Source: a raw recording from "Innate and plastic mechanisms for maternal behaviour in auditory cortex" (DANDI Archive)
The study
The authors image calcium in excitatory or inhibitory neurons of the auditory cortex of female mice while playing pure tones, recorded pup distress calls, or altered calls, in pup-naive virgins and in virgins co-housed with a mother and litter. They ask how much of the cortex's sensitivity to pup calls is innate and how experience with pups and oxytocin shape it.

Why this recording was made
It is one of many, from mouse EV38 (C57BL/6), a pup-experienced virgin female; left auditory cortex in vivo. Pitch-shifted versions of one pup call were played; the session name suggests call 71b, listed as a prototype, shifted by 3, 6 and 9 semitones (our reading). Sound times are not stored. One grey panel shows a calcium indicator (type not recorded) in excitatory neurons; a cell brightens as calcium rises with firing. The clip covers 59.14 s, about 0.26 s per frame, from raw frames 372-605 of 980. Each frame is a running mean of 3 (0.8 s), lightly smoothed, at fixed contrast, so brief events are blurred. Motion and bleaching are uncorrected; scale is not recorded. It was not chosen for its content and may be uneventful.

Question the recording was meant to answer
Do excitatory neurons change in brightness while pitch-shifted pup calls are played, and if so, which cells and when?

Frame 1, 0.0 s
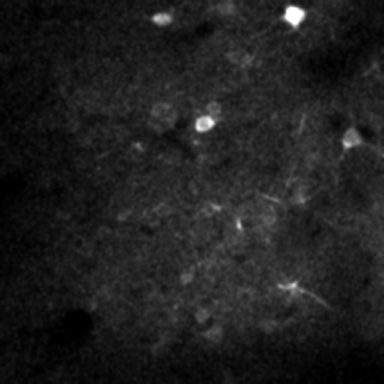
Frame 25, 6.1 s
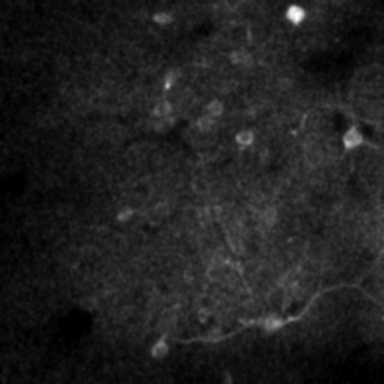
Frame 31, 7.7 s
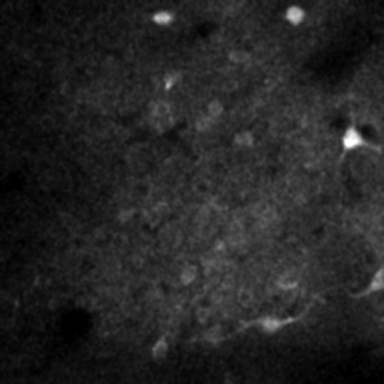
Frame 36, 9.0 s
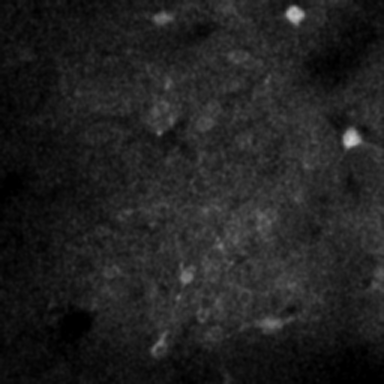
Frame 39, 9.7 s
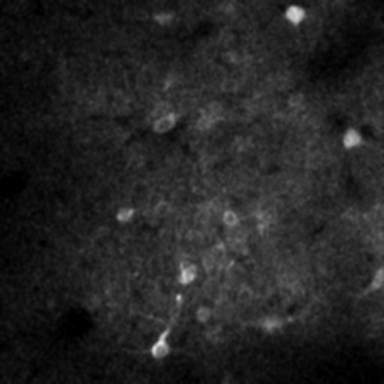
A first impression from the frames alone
A second, delayed recruitment window 1-2.5 s after neuropil peaks, using different cells each time. Frames: after the neuropil peaks at 8.0, 18.4, 28.7, 38.9 and 49.4 s, new cells or processes brighten at about 9.7-10.2 s (compact neuron, ringed somata, branched cell), 19.5-20.2 s (compact neuron again, right-edge process), 30.2-30.5 s (branched and straight processes, top soma), 40.5-41 s (radiating group, crossing dendrites, vessel-side neuron) and 50.4-50.9 s (vessel-side neuron, branched process). The activity at 0.0 s would also fit this phase. The notes treated most bursts as unrelated to the cycle. Inference: the neuropil rise could be the early input phase and this a late, offset-like or recurrent phase with variable membership. Many bursts also occur at other phases (for example 23.6, 35.3, 47.4 and 55.8 s), so the excess must be tested.

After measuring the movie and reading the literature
Late wave after background peaks: suggestive, unproven
In this one-minute clip, cells in a mouse's hearing cortex began brightening faster than average 1.5-3 s into 4 of 5 ten-second cycles, but the excess fails once we allow for choosing the time window afterwards, is not significant in any of five other movies, and mostly uses cells that also brighten at other times.

The claim was a second, delayed wave of cells after each cyclic brightening of the tissue background, with new members each time. The decisive tests, all 24 or so cycles and the sound times, could not be run. The tests that could be run are split.

The cycle is real here: neuropil rises in 5 of 5 full cycles and peaks about 1.3 s after multiples of 40 raw frames. That this is the sound schedule is inferred. The same phase shows in 10 of 25 cycles of other movies, but in 0 of 5 of the same mouse's tempo movie.

I segmented 73 active somata and processes and detected 210 onsets blind to phase. Frames 6-12 of the cycle (1.5-3.1 s) hold 58, 1.8 times expectation (per-trial shift p=0.002, global 0.013), also with equal weights. The rate exceeds the rest in 4 of 5 cycles, and four of the five largest bursts start at frames 6-8. The excess survives most method changes, but not the strictest merge with equal weights (p=0.19). By the reader's own criteria, on this clip, it is not refuted.

Against it: the window came from these same cycles, and chance yields as strong a window somewhere in the cycle in 9-69% of shuffles. A sign-flip test over five cycles gives p=0.062. The second-largest burst comes before the sound-phase mark. None of five other movies is significant, and their 24 pooled cycles give p=0.30. Two show mild trends (p about 0.06) in the reader's literal window; two have few onsets.

On membership, late cells are new within a cycle (2 of 58 started early in it), partly because slow decay hides repeats. They are not special across cycles: overlap matches chance draws and 31 of 39 start at other phases too. The branched process, vessel-side neuron and compact neuron each return.

Smoothing over three frames cannot create a 4-8 frame delay, and the excess persists without background subtraction. Excerpting five cycles could create a chance cluster. Image shift does not track onsets; arousal was unmeasured. Offset, recurrent and pitch-specific mechanisms are untested.

My reading is a locked input response with sparse bursting that clustered after it by chance (about 55%); a genuine delayed wave is about 30%. The nearest opened paper already describes differing ensembles on repeats of one sound. Only the timing would be new, and it is unproven. The source paper could not be opened.

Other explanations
1) Genuine delayed call-evoked wave (recurrent or state-related), about 30%. For: 4 of 5 cycles, 2 of 58 shared with the early phase, a second neuropil bump at frames 12-13 in 3 of 5 cycles. Against: no significant repeat; per-cycle sign-flip p=0.062.

2) Sound-triggered movement or arousal, a possible cause of rival 1. Published whisking starts 67-100 ms after sound, and image shift does not track onsets, but behaviour and slow arousal were not recorded here.

3) Classical offset response, about 5%. The two opened studies cut trials 0.8 s after sound onset or measured off-windows of hundreds of ms. Call length is unknown here, so not excluded.

4) Stimulus identity: three pitch shifts could recruit different cells. Order unknown; not testable. It would explain membership, not timing.

5) Background subtraction or segmentation, about 5%. Against: ratio 1.98 without subtraction and 1.8-1.9 after merging at r>0.6.

6) Running mean, indicator lag or excerpting, about 5%. A 3-frame mean moves onsets by about 1 frame, not 4-8. The excerpt matters more: 5 of about 24 cycles could show a chance cluster.

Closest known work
Nearest: PMC12685297 (opened). It states that repeats of one sound activate differing sparse ensembles in mouse auditory cortex. Same: variable membership. Differs: tones; no late window in the passages read. Left as new: only the possible 1.5-3 s timing after pup calls, which is unproven.

PMC13725235 (opened): onset, sustained and offset responses by two-photon; 0.5-s sounds, sub-second timing.

PMC7275866 (opened): more off responses to natural USVs in A2 after maternal experience; single-unit electrophysiology, sub-second.

PMC13326863 (opened): sound-triggered whisking and auditory cortex; short latency.

PMC8387235 (opened): growing cortical pup-call responses in co-housed virgins; no late wave in the passages read.

PMC6518203 (search abstract only): early and late components after auditory input in cerebellum.

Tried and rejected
Decisive tests that could not be run: the full 980-frame recording (232 frames available), alignment to sound times, and comparison by pitch shift.

Run: three background treatments, thresholds 3, 4, 6, 8, correlation merges 0.8, 0.6, 0.4, equal weighting, leave-one-out, look-elsewhere; per-cycle sign-flip, pooled movies, early-late sharing.

Positive controls: early onsets reach 2.3 times chance in EV42 (per-trial p=0.030, global 0.057) and 2.2 in NV120 (0.022, 0.035); six injected late events per cycle are detected 85% of the time. In the main clip itself early onsets show no excess (1.04, p=0.38).

Rejected: motion as driver, background subtraction as source, a second sound at mid-cycle (neuropil change at frame 25: -19, 42, -3, -38, 3, against 48-120 at frame 5).

Measurements against the cycle being the sound schedule everywhere: period 40 is best only in the main movie and EV30, and the same-mouse tempo movie shows 0 of 5 rises at frame 5.

